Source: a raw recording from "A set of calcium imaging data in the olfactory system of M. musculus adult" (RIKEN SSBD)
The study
In vivo two-photon GCaMP imaging of sensory neuron cell bodies, their axon terminals in olfactory bulb glomeruli, and mitral/tufted cell dendrites and cell bodies. The collection compares activity during nasal airflow (natural breathing, artificial sniffing or continuous flow) and during odors at several dilutions.

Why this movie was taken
It is one trial of many, not chosen for its content and possibly uneventful. It films mitral/tufted cells (dendrites in glomeruli, inferred) in the olfactory bulb of a living mouse; GCaMP variant not recorded. Benzaldehyde 1:100000 and continuous airflow in place of sniff pulses are both inferred from file labels; the odor itself may be pulsed. Stimulus times are not recorded; the first of six presentations is put at about 48 s, inferred from sampled trials of the series. Both panels show the same 509 x 24 µm strip (0.66 µm per displayed pixel). Top: fluorescence in gray. Bottom: dF/F against the 41-46 s mean, blurred 4 µm: black no change, red +30%, yellow +80%, white +150% or more, blue -25%, cyan -50%. 188 frames, 0.106 s apart, each the mean of 3 scans, cover 41.0-60.8 s of 315 s. No motion or bleaching correction; detector offset not subtracted.

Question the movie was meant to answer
Does mitral/tufted calcium signal change around the inferred odor time under continuous airflow and, if so, where, when and in which direction?

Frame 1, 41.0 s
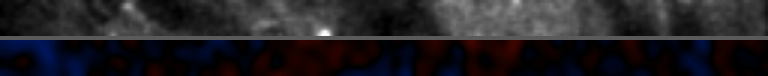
Mitral and tufted cells, the output neurons of the olfactory bulb, fill this strip with GCaMP, which brightens when calcium enters as they depolarize and spike. The broad, finely mottled patch, roughly 120 µm across, is the size of a mouse glomerulus and probably holds their interwoven apical tufts. Dimmer gaps may be the spaces between glomeruli, and the compact bright spot, about 10 µm wide, could be a small tufted cell body or a thick dendrite cut across.

In each glomerulus, sensory axons sharing one odorant receptor release glutamate onto these tufts, while local interneurons shape the output through inhibition. Breathing normally paces this input, partly because many sensory neurons also respond to airflow pressure. Steady flow should remove that rhythm, so the trial asks whether dilute benzaldehyde alone excites, suppresses or leaves unchanged each tuft.

The cells now appear to be at rest, about 7 s before the inferred odor. Calcium deviations are weak and patchy in both directions, and none fills the presumed glomerulus. This moment belongs to the baseline, so such scatter is expected from noise and ongoing activity. Resting brightness also reflects GCaMP expression and tissue in focus, so brighter patches are not necessarily more active.

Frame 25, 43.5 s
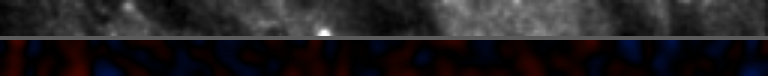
The mitral and tufted cells stay near rest, and the presumed glomerular tuft ends the interval as it began. Its calcium signal dips by about 5% across much of its width around 42.2-42.3 s, then returns to baseline, too small and brief to call inhibition.

The one broader fluctuation is in the dim neuropil at the far end of the strip from that tuft. There GCaMP rises together across roughly 60 µm, averaging +13% and locally about +20% at 41.7 s, and is near or slightly below baseline from 42.1 s. That is several times the usual frame-to-frame scatter of this tissue, so a short spontaneous burst in dendrites sharing input is likelier than noise; steady airflow does not silence the bulb's own circuits. A slight shift in focus could still mimic it, and a single occurrence cannot settle this. It comes about 6 s before the inferred odor, so benzaldehyde is an unlikely cause. It does show how large a brief local fluctuation can be without odor.

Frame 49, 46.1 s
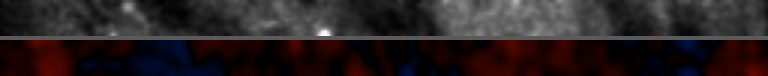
The mitral and tufted tufts in the presumed glomerulus rise and fall together in a slow rhythm, before any odor. Averaged over the patch, their GCaMP peaks 5-8% above baseline at 43.7, 44.5 and 45.2 s, locally up to about +20% in the last, with troughs near -6% at 44.2 and 44.9 s, and is raised again by about 4% at 46.1 s. Each swing largely respects the patch borders, as expected if one glomerulus acts as a unit: its tufts share sensory input and are coupled by gap junctions and glutamate spillover.

A cycle of about 0.8 s could come from breathing. In anesthetized rats about a third of mitral/tufted cells oscillate with respiration without odor (PMC3432043), but constant nasal airflow produced no such rhythm (PMC3027679). So either the flow here still pulses or the circuit supplies its own cycle, for instance through rhythmically bursting external tufted cells. A focus shift is less likely, because neighbouring tissue does not share the rhythm and structures hold still, but it is not excluded.

All of this precedes the inferred odor, so an odor response must exceed these swings or be locked to the presentations.

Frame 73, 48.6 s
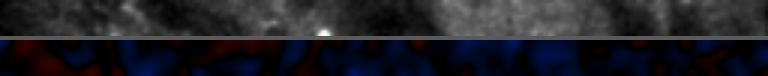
The mitral and tufted cells show no clear odor response by 48.6 s, only about 0.6 s past the inferred onset. Instead, the presumed glomerular tuft keeps its slow rhythm: GCaMP averages about +5% at 46.3 s, slightly below baseline at 46.4-46.5 s, +5% at 47.4 s, slightly below baseline at 47.6 s, and +4% at 47.9-48.0 s. The spacing is less even than before, as weak input shared by coupled tufts might be.

The tuft then dips to about -6% at 48.3 s and has partly recovered, to about -3%, by 48.6 s. Benzaldehyde could be recruiting inhibition from periglomerular cells, or reducing tonic sensory input, but the earlier troughs of the rhythm were just as deep, and by 48.6 s the slight dimness extends into neighbouring tissue. It needs to deepen or persist to count as suppression.

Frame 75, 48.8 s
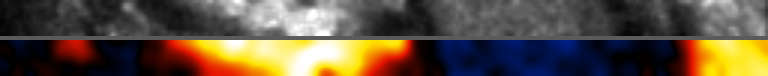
Mitral and tufted cells in two territories now fire strongly together, probably the first benzaldehyde response. Tufts around the compact bright spot go from baseline at 48.6 s to roughly +30-50% at 48.7 s and +80% to over +150% at 48.8 s, across up to about 160 µm, wide enough for more than one glomerulus. Another group at the strip's near end, beyond the presumed glomerulus, lags slightly, from about +15% to +85%. In the dim far-end tissue, a spot roughly 15-20 µm wide jumps to nearly +30% at 48.8 s, perhaps one cell or dendrite. The strong rises far exceed the earlier swings, and neighbouring structures hold their position, so movement is unlikely.

Sensory axons whose receptors bind benzaldehyde are probably releasing glutamate here, with recurrent excitation among tufts steepening the rise. These territories were dim at rest, so some areas I called gaps are more likely quiet glomeruli.

The original glomerulus is not excited; it sinks from about -3% to -7% as its neighbours rise, just past its earlier troughs. Lateral inhibition is possible, but its own rhythm could place a trough here. The timing, about 0.8 s after the inferred onset, fits odor, pending repeats.

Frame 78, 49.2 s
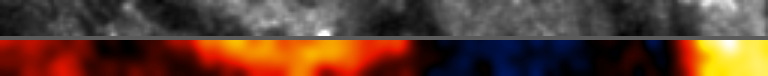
The two excited mitral/tufted territories now separate in time. Around the compact bright spot, GCaMP holds its peak through 48.9 s, then falls to about +50% by 49.2 s, a drop fast enough to suggest that firing has slackened sharply. The near-end group peaks one frame later, locally exceeding +150% at 48.9-49.1 s, and has fallen to about +100%. Differences in receptor affinity could set these latencies. The decline could reflect feedback inhibition from periglomerular and granule cells, or a short odor pulse ending.

The dim far-end neuropil rises from near baseline at 48.8 s to an average of about +18% at 49.2 s, locally near +30%. It covers the same width as its 41.7 s blip but is somewhat stronger, so weaker, later recruitment is possible if it persists.

The original glomerulus reaches its lowest level so far, about -9% across its width at 49.0 s, exactly as its neighbours peak, and eases to -4% by 49.2 s. That timing fits lateral inhibition, which in mice is strong from only about 5% of surrounding glomeruli (PMC6367436). A drop in its own input, or its pre-odor rhythm falling out of step with the odor burst, would look the same. A general dimming would not, since neighbouring dim tissue changes much less.

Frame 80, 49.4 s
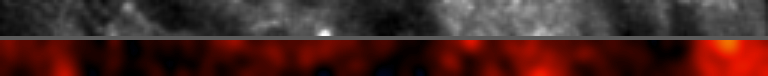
The mitral and tufted cells in both excited territories probably stop most of their firing, ending a burst that lasted well under a second. Around the compact bright spot, GCaMP falls from about +50% at 49.2 s to near +25% at 49.3 s and +10% at 49.4 s. The near-end group follows the same course later, from about +100% to roughly +30%. Because GCaMP lags as calcium is cleared, spiking must have dropped even sooner. A brief odor pulse would explain this, as would feedback inhibition cutting short a longer one; without stimulus times the two look alike.

The far-end neuropil also fades, to about +10%, so its rise was brief rather than sustained recruitment.

The original glomerulus instead swings from about -4% to +14% within two frames, locally near +30%. None of its pre-odor rises averaged more than +8%, so ordinary spontaneous activity is an unlikely explanation. Rebound from inhibition would fit, as would odor input that reaches this glomerulus later in each cycle.

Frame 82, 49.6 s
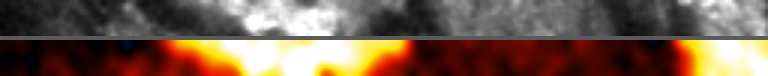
The mitral and tufted cells in both excited territories burst again. Around the compact bright spot, GCaMP goes from near +10% at 49.4 s to about +50-90% at 49.5 s and locally above +150% at 49.6 s, across about 160 µm as before. The near-end group rises only from about +30% to +45% at 49.5 s, then jumps to a similar level, so any lag is now shorter than one frame. One elongated structure in the larger territory, which rose less than its surroundings in the first burst, now leads them at 49.5 s.

This burst starts about 0.7 s after the first in the same territories, which strengthens the case for odor-driven glomerular input. Something gates that drive: pulsed odor, breathing-linked airflow despite the inferred steady flow, or the bulb's own cycle, since external tufted cells can burst rhythmically. The original glomerulus already swung about every 0.8 s before odor, so a pre-existing cycle is the more economical explanation, though two bursts cannot prove it.

The compact spot rises proportionally much less than its surroundings, perhaps because it is a weakly responding cell. The original glomerulus reaches about +16% at 49.5 s and drops to +10% at 49.6 s, so it falls as its neighbours rise; the far-end tissue stays quiet.

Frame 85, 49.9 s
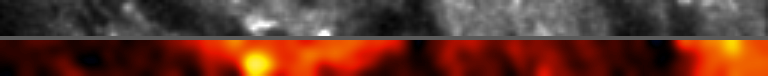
The mitral and tufted cells in both excited territories are winding down their second burst, on much the same schedule as the first. Around the compact bright spot, GCaMP starts to ease at 49.7 s and falls through about +80% at 49.8 s to roughly +40-50% at 49.9 s. The near-end group holds its peak to 49.7 s and declines slightly behind. The repeated brevity suggests gated drive or feedback inhibition, still indistinguishable, rather than odor input simply running out.

Decay is uneven. The elongated structure in the larger territory, roughly 15 µm wide, is still near +100% at 49.9 s. It could be a tufted cell body or thick dendrite, where calcium clears more slowly than in fine tufts, or a cell still firing.

The original glomerulus is close to baseline, +2 to +5%, while its neighbours peak at 49.7-49.8 s, then rises to an average of +15% at 49.9 s as they fall. It did this after the first burst too, and both rises are about twice its largest pre-odor swing. Opposite phasing, through rebound from inhibition or later-arriving input, is therefore likelier than spontaneous bursting.

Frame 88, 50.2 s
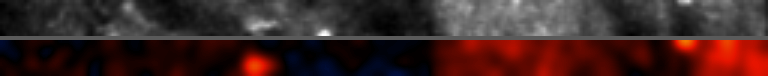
The mitral and tufted tufts around the compact bright spot finish their second burst and fall quiet. Their GCaMP drops from about +40% at 49.9 s to near +20% at 50.0 s, is close to baseline at 50.1 s, and by 50.2 s is slightly below it in places. That last dip is within the usual scatter, so it is weak evidence for inhibition.

The elongated structure declines from about +100% to +40%, halving in roughly 0.25 s against 0.15 s for the tufts. It matches a structure bright at rest, so somewhat slower calcium clearance in a cell body or thick dendrite would explain this without continued firing.

The original glomerulus reaches its strongest activation so far, averaging about +20% across its width at 50.0-50.1 s and locally +35-40%, more than twice any pre-odor swing, and eases to +14% by 50.2 s. It has now peaked after each burst of its neighbours and stayed low during both, so it probably responds to the odor cycle out of step with them. Rebound, a later sensory input and an odor-strengthened rhythm of its own all remain possible.

The near-end group falls to about +16% by 50.1 s, then turns up to about +25% at 50.2 s, with a small spot at its edge near +40%. This could open a third burst, but this group previously came second.

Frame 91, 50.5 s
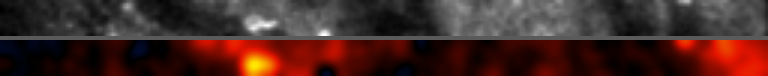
The mitral and tufted cells in the larger territory are starting a third, much weaker burst. It begins around 50.3-50.4 s, about 0.9 s after the second, so the cycle holds only roughly, and the tufts climb gradually to only +20-25% by 50.5 s, whereas the second burst reached far more in two frames. Odor drive may be ending, or adaptation, transmitter depression or inhibition may be blunting it.

The elongated structure strengthens first, from about +40% to +50% at 50.3 s, when most surrounding tufts are still near baseline, then reaches about +80%. It is therefore firing again, not just clearing calcium slowly. An external tufted cell could lead its glomerulus this way, though its high signal may simply reveal the onset earlier. The compact bright spot does not join.

The near-end group holds at about +25-30%, locally higher, so its upturn has become a plateau rather than a burst. The original glomerulus fades from about +13% at 50.3 s to +6% as its neighbours rise, continuing the alternation.

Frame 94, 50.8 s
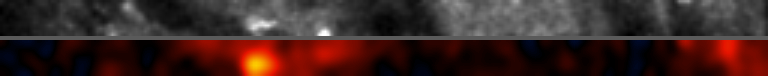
The mitral and tufted cells let their third burst fade without it ever becoming a full response. Around the compact bright spot, tuft GCaMP peaks near +25% at about 50.6 s and slips to just under +20% by 50.8 s. The near-end group holds at about +27%, locally above +40%, until 50.7 s, then drops within a frame to around +15%, leaving one patch near +30%. It still trails the larger territory, so its plateau may have been a weak, prolonged version of the same burst. The rhythm thus outlasts the strong drive, as expected if the odor is clearing while a breathing-linked or intrinsic cycle continues, though adaptation or inhibition could also shrink the response.

The elongated structure stays near +80% and eases only to about +70%. After the second burst it lost more than half its signal in 0.3 s, so slow clearance alone cannot hold it up now; it is probably still firing.

The original glomerulus peaks at only about +9% at 50.6 s, together with its neighbours, and falls to about +3%. This weakens strict alternation, although the rise is no larger than its pre-odor swings.

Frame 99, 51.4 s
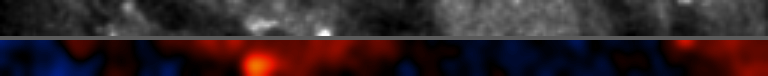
The mitral and tufted cells produce at most a faint fourth cycle, near 51.2 s, where a spacing of about 0.8 s would put it. The near-end group rises from about +14% to +21%, the elongated structure from about +57% to +63%, and tufts around the compact bright spot hold at +15-20%, all within one frame. Each step alone is close to scatter, but they coincide. The rhythm therefore seems to continue while the strong drive is gone. Fading odor input fits, as do adaptation or inhibition.

The elongated structure otherwise declines from about +70% to +50%. This is several times slower than its fall after the second burst, so its firing is winding down rather than stopped.

In the dim far-end tissue, the spot that lit up with the first burst jumps again, to about +30% at 51.2 s, and decays over two frames. Return at the same place, 15-20 µm across, makes one cell or dendrite firing briefly likelier than noise. Tissue beside it and the original glomerulus end slightly below baseline, too weakly to establish suppression.

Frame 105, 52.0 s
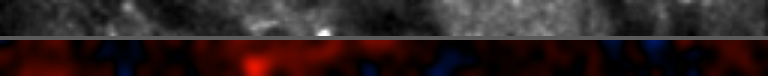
The mitral and tufted cells keep subsiding, and no clear burst appears in either excited territory near 51.9-52.0 s, the next slot for a 0.8 s rhythm. Tufts around the compact bright spot still hold about +10%. They fell from above +150% to baseline within about 0.5 s after the second burst, so weak continuing input and firing is likelier than slow clearance.

The elongated structure declines from about +50% to +30%. Its signal now takes roughly 1 s to halve, about four times longer than after the second burst, and the surrounding tufts fade almost as slowly, halving in about 0.8 s. Clearance in the same structure should not change that much, so both probably follow a shared, slowly weakening drive, as when odor lingers and leaves the nose.

The near-end group flickers to about +25% locally at 51.8 s, then sinks to about +4% by 52.0 s, closer to rest than the larger territory. The far-end neuropil and original glomerulus recover from slightly below baseline to at or just above it, so their dip was not lasting suppression.

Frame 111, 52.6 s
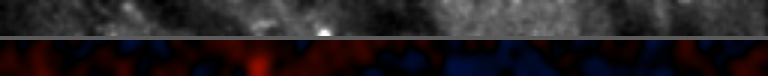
The mitral and tufted cells in the two excited territories come close to rest, with no new burst. The near-end group's residual signal stays within a few percent of baseline, about +4-7%. Tufts around the compact bright spot also fall from about +10% to +4%. The elongated structure eases from about +28% to +20% without refiring, still halving over about 1 s, as expected if its drive keeps weakening.

The original glomerulus slips below baseline from 52.2 s, averages about -5% at 52.4 s, locally near -9%, then partly recovers. Its neighbours are slightly raised at 52.4 s, so this is not a dimming of the whole strip. Reduced tonic input or inhibition from local interneurons could produce it, but a slight focus shift could too. Troughs of this depth came before the visible excitation, so this one is probably ongoing fluctuation rather than delayed odor suppression.

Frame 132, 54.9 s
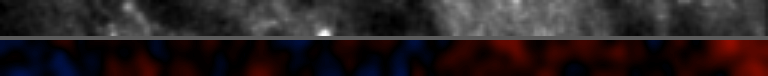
The mitral and tufted cells have largely returned to spontaneous activity, with no renewed strong burst. The elongated structure drifts from about +15-20% at 53.0 s to +5%, so its response is nearly over. The tufts around it scatter close to baseline by 54.9 s.

Weak local events continue. The far-end spot fires again at 53.9 s, to about +25% with a decay over a few frames, and more weakly, about +14%, at 54.7 s. The near-end group averages about +9% at 54.1 s, falls to about +2% at 54.6 s and returns to about +9% at 54.9 s. Both pairs are spaced about 0.75 s, close to the strong bursts, so a cycle may persist at low amplitude; two small peaks each do not establish it.

The dim far-end neuropil rises together to an average of about +10% across some 50 µm at 53.4 s and is near baseline by 53.6 s. This repeats its pre-odor blip, favouring spontaneous shared bursts, though focus remains possible.

The original glomerulus moves from slightly below baseline to about +7% at 54.8 s, within its usual range and showing no lasting suppression.

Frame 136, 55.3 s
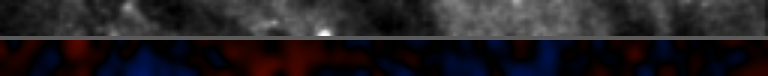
The mitral and tufted cells in the near-end group finish another small, brief activation. Their GCaMP falls from about +9% at 54.9 s to scatter around baseline by 55.3 s. This peak came about 0.75 s after the one at 54.1 s, which is close to the spacing of the strong bursts. A weak breathing-linked or intrinsic cycle could therefore persist without strong odor drive. The far-end spot is beginning to brighten again at 55.3 s, which would fit its own spacing.

The original glomerulus stays mildly raised across its width, about +5%, through 55.1 s, then drops to slightly below baseline by 55.3 s. Here it rises and falls roughly with the near-end group, unlike its opposite phase during the strong bursts, so that opposition may need strong drive in its neighbours. Shared weak input would fit the present swing, as would coincidence or a small focus change.

Tufts around the elongated structure flicker at about +5%, too weakly to count as a new burst.

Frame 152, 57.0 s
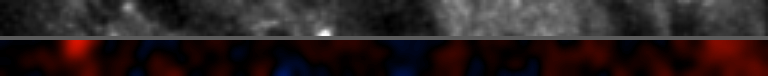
The mitral and tufted cells stay mostly near rest, but a weak cycle of about 0.8 s continues at one point in the dim far-end tissue. The spot there, 15-20 µm wide, brightens by about 14% at 55.4 s and 12% at 56.3 s, and by nearly 30% at 57.0 s. These follow its events at 53.9 and 54.7 s at intervals of about 0.75-0.85 s. One cell or dendrite driven by breathing-linked input or bursting on its own would do this, and the repeated place and spacing make noise unlikely.

The near-end group does not keep this beat. It shows no clear rise near 55.7 s, then averages about +5% at 56.4 s and +10% at 57.0 s, only the last together with the spot. Irregular local bursting or fluctuating sensory input is likelier there.

The original glomerulus drifts between slightly below baseline and about +2%, within its usual range. The elongated structure is now lost in the scatter around baseline.

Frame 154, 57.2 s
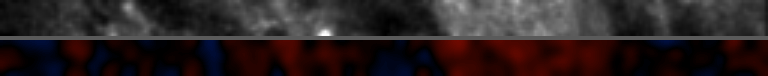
The mitral and tufted tufts of the original glomerulus rise together in another mild, shared activation. Their GCaMP goes from about +2% at 57.0 s to +7% across nearly the whole width by 57.1-57.2 s, locally about +12%, stopping near the patch borders. This matches the pre-odor rises in size, so spontaneous activity in coupled tufts is likelier than a late odor effect, though a small focus change remains possible.

The near-end group falls from about +10% to +4% and then +2%, a decline about as quick as after its strong bursts, so its small peak may have been real firing.

The far-end spot outlasts its first frame, at about +22% at 57.1 s and +9% at 57.2 s. That decay fits one cell or dendrite firing briefly, as in its earlier events. Tufts around the compact bright spot reach only about +5%, within their scatter.

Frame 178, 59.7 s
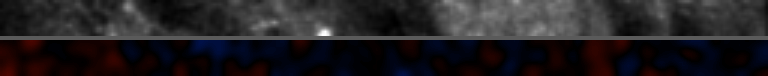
The mitral and tufted cells stay near rest, and neither excited territory bursts again. The far-end spot fires once more, about +16-18% at 57.8-57.9 s, roughly 0.8 s after its 57.0 s event, and then shows no further clear event. A weak cycle in one cell or dendrite can thus outlast the strong bursts by about 8 s, and then lapse.

The original glomerulus's shared rise is over by 57.5 s, when its tufts are at or slightly below baseline. That brevity fits its earlier spontaneous activations rather than a delayed benzaldehyde response. The tufts then dip weakly at 57.9-58.0 s and to an average of about -5% at 59.2-59.3 s, before returning just above baseline by 59.7 s. The second dip extends faintly into the larger territory and the dim tissue between them, so a small focus or brightness change is possible, as is a brief fall in shared input.

The dim far-end neuropil varies within a few percent of baseline, its usual scatter. Roughly 10 s after the strong bursts, this quiet supports a transient response, but later presentations are needed to confirm that odor caused it.

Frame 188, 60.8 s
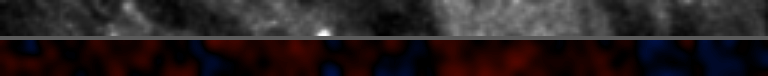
The mitral and tufted tufts of the original glomerulus swing as a unit again, this time in both directions. Their GCaMP sinks to about -6 to -7% across most of the patch at 60.0-60.1 s, still near -5% at 60.3 s, then turns to about +6% by 60.5 s and stays mildly raised at 60.8 s. Unlike the 59.3 s dip, this one largely stops at the patch borders, so a brief fall in shared input or local inhibition becomes more plausible, though focus is not excluded. A burst after release from inhibition could follow, but the swing is about the size of those before odor.

The dim far-end neuropil rises together across about 55 µm from 60.3 s, averages +10-11% at 60.4-60.5 s and is nearly baseline by 60.6 s. After similar events at 41.7 and 53.4 s, well away from the strong bursts, this favours recurrent spontaneous input.

Neither strongly excited territory bursts again. The probable odor response therefore remains the strong pair at 48.7-50.0 s with its weak third cycle and the out-of-step rises of the original glomerulus, untested against later presentations.

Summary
In the olfactory bulb, sensory axons excite mitral and tufted cell tufts within glomeruli, and local inhibition shapes the output; GCaMP reports the resulting calcium. From 41.0 to 48.6 s the cells showed only small fluctuations, but the presumed glomerulus already rose and fell as a unit about every 0.8 s, by some 5-8%. At 48.7-48.8 s, tufts around the compact bright spot fired strongly together across about 160 µm. The near-end group followed within a frame, and both locally exceeded +150%. They fell steeply by 49.4 s, burst again at 49.5-49.6 s, and had largely subsided by 50.1 s. The original glomerulus moved the other way: lowest, about -9%, at the first burst, then +16% at 49.5 s and +21% at 50.0 s as its neighbours fell. A third cycle at 50.3-50.6 s averaged only about +25-30% in the tufts, while one elongated structure reached about +80%. No strong burst followed. Residual signal faded over the next few seconds, and a small far-end spot kept flashing about every 0.8 s until 57.9 s. Receptor-specific sensory drive probably selected the two territories; what divided it into bursts is unknown.

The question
Partly answered. Calcium increases strongly near the inferred odor time, in two territories, at 48.7-49.3 s and 49.4-50.0 s, with a weak third rise near 50.5 s. The far-end neuropil rises briefly to about +18% at 49.2 s. The original glomerulus responds weakly and out of step: its dip at 49.0 s is only slightly deeper than its pre-odor troughs, so suppression is not established, but its rises at 49.4-50.2 s are about twice its largest pre-odor swing. The 48.8 and 50.0 s frames show these opposite patterns best; 41.0 and 60.8 s show the quiet state. Size and place make the event distinct, but one presentation with inferred timing and airflow cannot prove that benzaldehyde caused it.

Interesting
1. A cycle of about 0.8 s appears before odor in the original glomerulus (1.2 Hz), during odor in the bursts (starts about 0.7, then 0.9 s apart), and afterwards in one far-end spot (six events at 53.9-57.9 s). Pulsed odor alone would not explain the cycles before and after. In rats, constant nasal airflow produced no breathing rhythm in the bulb (PMC3027679), so either the flow still pulses or the circuit cycles by itself. I am fairly confident of each rhythm, less that they are one. Recording respiration and odor at the nose would test this.

2. The elongated structure rises before most surrounding tufts in the third cycle. It halves in about 0.25 s after the second burst but takes about 1 s after the third, when the tufts also fade slowly. Continued, weakening drive explains this better than slow calcium clearance. It could be a tufted cell body or thick dendrite, perhaps one that leads its glomerulus; the decay difference is fairly certain, the lead less so. Tracing it in a z-stack and recording its spikes would help.

3. The original glomerulus is low while its neighbours burst and high as they fall, twice in a row. Lateral inhibition with rebound, later-arriving input, or an odor-strengthened rhythm of its own could do this. Confidence in the opposition is good for the strong pair only. Repeats locked to odor and breathing, with a calcium-insensitive marker to exclude focus changes, then block of local inhibition, could separate these.

